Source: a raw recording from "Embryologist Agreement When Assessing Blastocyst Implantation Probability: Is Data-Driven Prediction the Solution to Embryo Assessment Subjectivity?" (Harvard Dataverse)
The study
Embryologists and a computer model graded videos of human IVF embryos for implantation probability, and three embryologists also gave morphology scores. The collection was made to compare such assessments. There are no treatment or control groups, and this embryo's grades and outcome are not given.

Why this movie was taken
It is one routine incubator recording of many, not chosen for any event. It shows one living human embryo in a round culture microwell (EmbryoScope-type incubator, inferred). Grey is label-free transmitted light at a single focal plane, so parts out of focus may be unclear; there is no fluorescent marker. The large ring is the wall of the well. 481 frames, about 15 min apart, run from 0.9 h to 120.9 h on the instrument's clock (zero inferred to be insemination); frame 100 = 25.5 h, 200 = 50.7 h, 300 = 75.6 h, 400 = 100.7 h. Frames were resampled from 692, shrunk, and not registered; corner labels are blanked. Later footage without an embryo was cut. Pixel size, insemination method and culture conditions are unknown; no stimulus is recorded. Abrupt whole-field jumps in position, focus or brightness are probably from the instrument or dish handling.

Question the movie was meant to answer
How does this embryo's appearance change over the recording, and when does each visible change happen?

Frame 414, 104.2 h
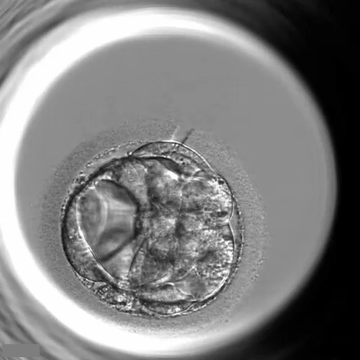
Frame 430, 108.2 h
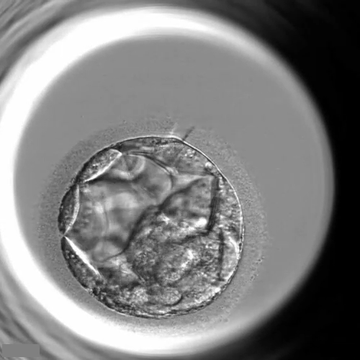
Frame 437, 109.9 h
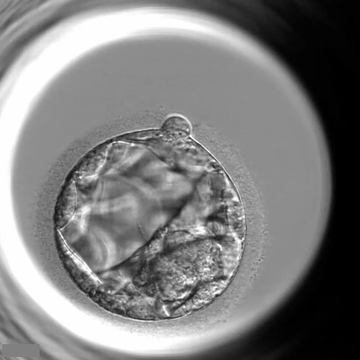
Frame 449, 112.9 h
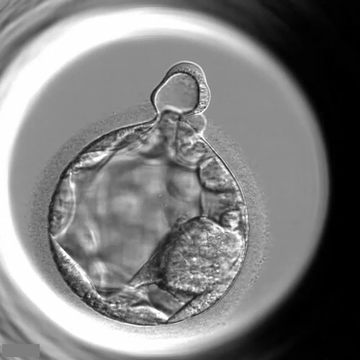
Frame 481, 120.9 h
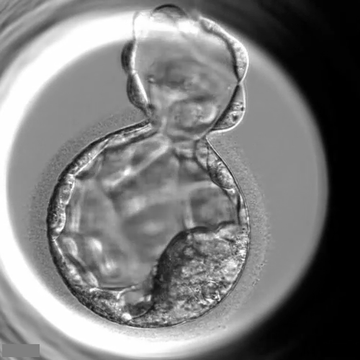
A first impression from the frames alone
Inner cell mass rounds up as the second hernia lobe inflates at the far side of the embryo. Frames: the mass is a smooth rounded body at 113.9 h, a tall steep-faced mound at 117.4 h and broadly spread at 120.9 h. The notes time the mound to 116.9-117.7 h, matching inflation of the side lobe at 116.7-117.2 h. Inference: opening of a new fluid outlet may briefly lower cavity pressure and wall tension, letting the mass round up, after which renewed tension spreads it. If so, the mass reports cavity mechanics at a distance. A contraction of the mass that pushes fluid outward would reverse the causal order, and coincidence is possible because this is one event.

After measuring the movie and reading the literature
Inner cell mass briefly bulges while hernia inflates
In one hatching human blastocyst (1 of 3 examined), the clump of cells that would form the fetus bulged into the fluid cavity and flattened again within about three hours, starting in the same 15-minute frame as the hernia began to change and well before its second lobe was full; which caused which is not resolved.

The first reader noticed that, in a hatching human blastocyst, the inner cell mass stood up as a steep mound as a second lobe inflated outside the zona, and proposed that the new lobe relieved cavity pressure and let the mass round up. Neither pressure nor tension can be measured in this recording, so the cause is untested.

The mound is real, in one event in one embryo. The mass's cavity face was steady to about 2 px per frame, advanced 26 px, a quarter of the body radius, between 115.9 and 117.4 h, and was back near its starting place by about 118.7 h. Five of five usable tracker thresholds show it. Drift and focus at the zona do not change. Hand outlines give about 20% more section area on a nearly fixed footprint. A single focal plane and a 15-minute step could still turn rolling of the mass into part of that gain, and blur the order of events.

The order is only partly resolved. The mass, the sac area and the sac's side edge all first depart from baseline in the same frame, at 116.4 h, when a fluid pocket opens in the neck of the hernia. The side lobe fills at 116.9-117.15 h, after about half of the rise. Its full inflation therefore did not start the mound, but an earlier opening of the neck could have. The mass then flattened while the sac stayed full.

A local contraction is my best guess, at about one in three. Blebs stand on the mass at its peak and some wall cells round up. Against it, wall texture rises in only 3 of 8 sectors, and in two of those it stays high after the mass subsides. The reader's pressure drop is nearly as likely; chance cell behaviour and rolling remain.

One measurement favours a mechanical link. Over 21 ordinary steps before the event, the mass flattened when the sac grew and bulged when it shrank (rho -0.77; -0.72 to -0.83 over five thresholds). A tracker that wandered gave weaker values, down to none, and the relation has been seen in this embryo only. During the event both rose together.

Two other movies show no equivalent (0 of 2), judged by eye, but neither has a second lobe, so they hardly test it. Blastocyst contraction, including weak contraction linked to hatching, is known (PMC10546075). A possibly closer mouse paper could not be opened, nor could the source paper be found. I rate it a new case of a known kind, of modest interest.

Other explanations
1. Pressure drop on opening of an outlet (the first reader's mechanism), ~30%.
For: the neck pocket opens in the same frame (463) as the mass's first >2 SD move. In frames 441-461 (21 steps, this embryo) mass advance and sac growth go in opposite directions, Spearman -0.77, -0.72 to -0.83 over thresholds 70-90 and -0.65 to -0.69 with the side edge, as a shared cavity pressure would give.
Against: the full side lobe comes after half of the rise, so it is not the start; only an earlier neck opening could be. During 462-467 the sign is reversed (+0.72, n=6, p=0.10), which an outlet or a contraction could both give.

2. Independent behaviour of the cells of the mass (division, blebbing, sorting) coinciding by chance, ~20%. For: n=1; few wall sectors change. Against: full return within ~3 h.

3. Rolling or tilting through the focal plane, ~15%. For: section area is not conserved and texture within the mass changes at 467-469. Against: fixed end points, no peripheral slip through 467, flat zona focus. Slips of 1-4 deg at 457, 468, 471-472, 477 and 479, with low correlations (0.24-0.57) on the far wall at 467-469, mean small movements cannot be excluded.

4. Drift, focus change or spliced frames as the source of the mound: unlikely.

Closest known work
PMC10546075 (opened by passages), the nearest opened: meta-analysis of spontaneous human blastocyst collapse, citing weak contraction (<20% volume) that may aid hatching, and 'pumping'. Same: contraction and re-expansion of blastocysts. Differs: collapse is defined by volume or wall-zona separation, not by mass shape. Left as new: a timed, reversible bulge of the mass alongside hernia inflation, in one embryo.

PMC6912163 (opened by passages): deflating mouse blastocyst cavities impairs lineage specification and sorting. Same: cavity state affects the mass. Differs: fate over hours, not shape.

PMC5383253 (opened; search terms hit only references; abstract): hatching site and inner cell mass in mouse time-lapse.

PMC4491087 (could not be opened): title, from the reference list in a check, reports aberrant inner cell mass behaviour with frequent collapses in mouse; it may contain this.

PMC6086804 (could not be opened): contraction and embryo competence.

Searches in checks returned no abstract reporting mass height against sac size.

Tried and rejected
- My first reading, that the mass moved one frame before any sac change, was withdrawn: the first step (3.5 px at 462) is under 2 SD, and mass and sac both pass 2 SD at 463.
- 'Tissue-wide' contraction was withdrawn: 3 of 8 wall sectors.
- Rounding by loss of wall contact was rejected: base chord nearly constant.
- The inverse coupling depends on the tracker. The dynamic-programming tracker gave -0.42 (p=0.06, n=21), -0.28 (445-461) and -0.01 (450-461), but its overlays show it wandering onto out-of-focus cavity structures. Thresholds 95 and 100 gave -0.58 and -0.43, falling to -0.42 and -0.17 for 450-461; there the baseline SD is 11-13 px, so those trackers failed. P values ignore serial correlation.
- First sac segmentation merged with the well ring. The replacement is clipped at the ring, x=135 and y=130 from about 466; frames 476-477 are unreliable.
- Some rows of a check print missing values as large integers; only medians were used.
- A second registration patch at lower left moved up to 6 px at 430-452, before the event.

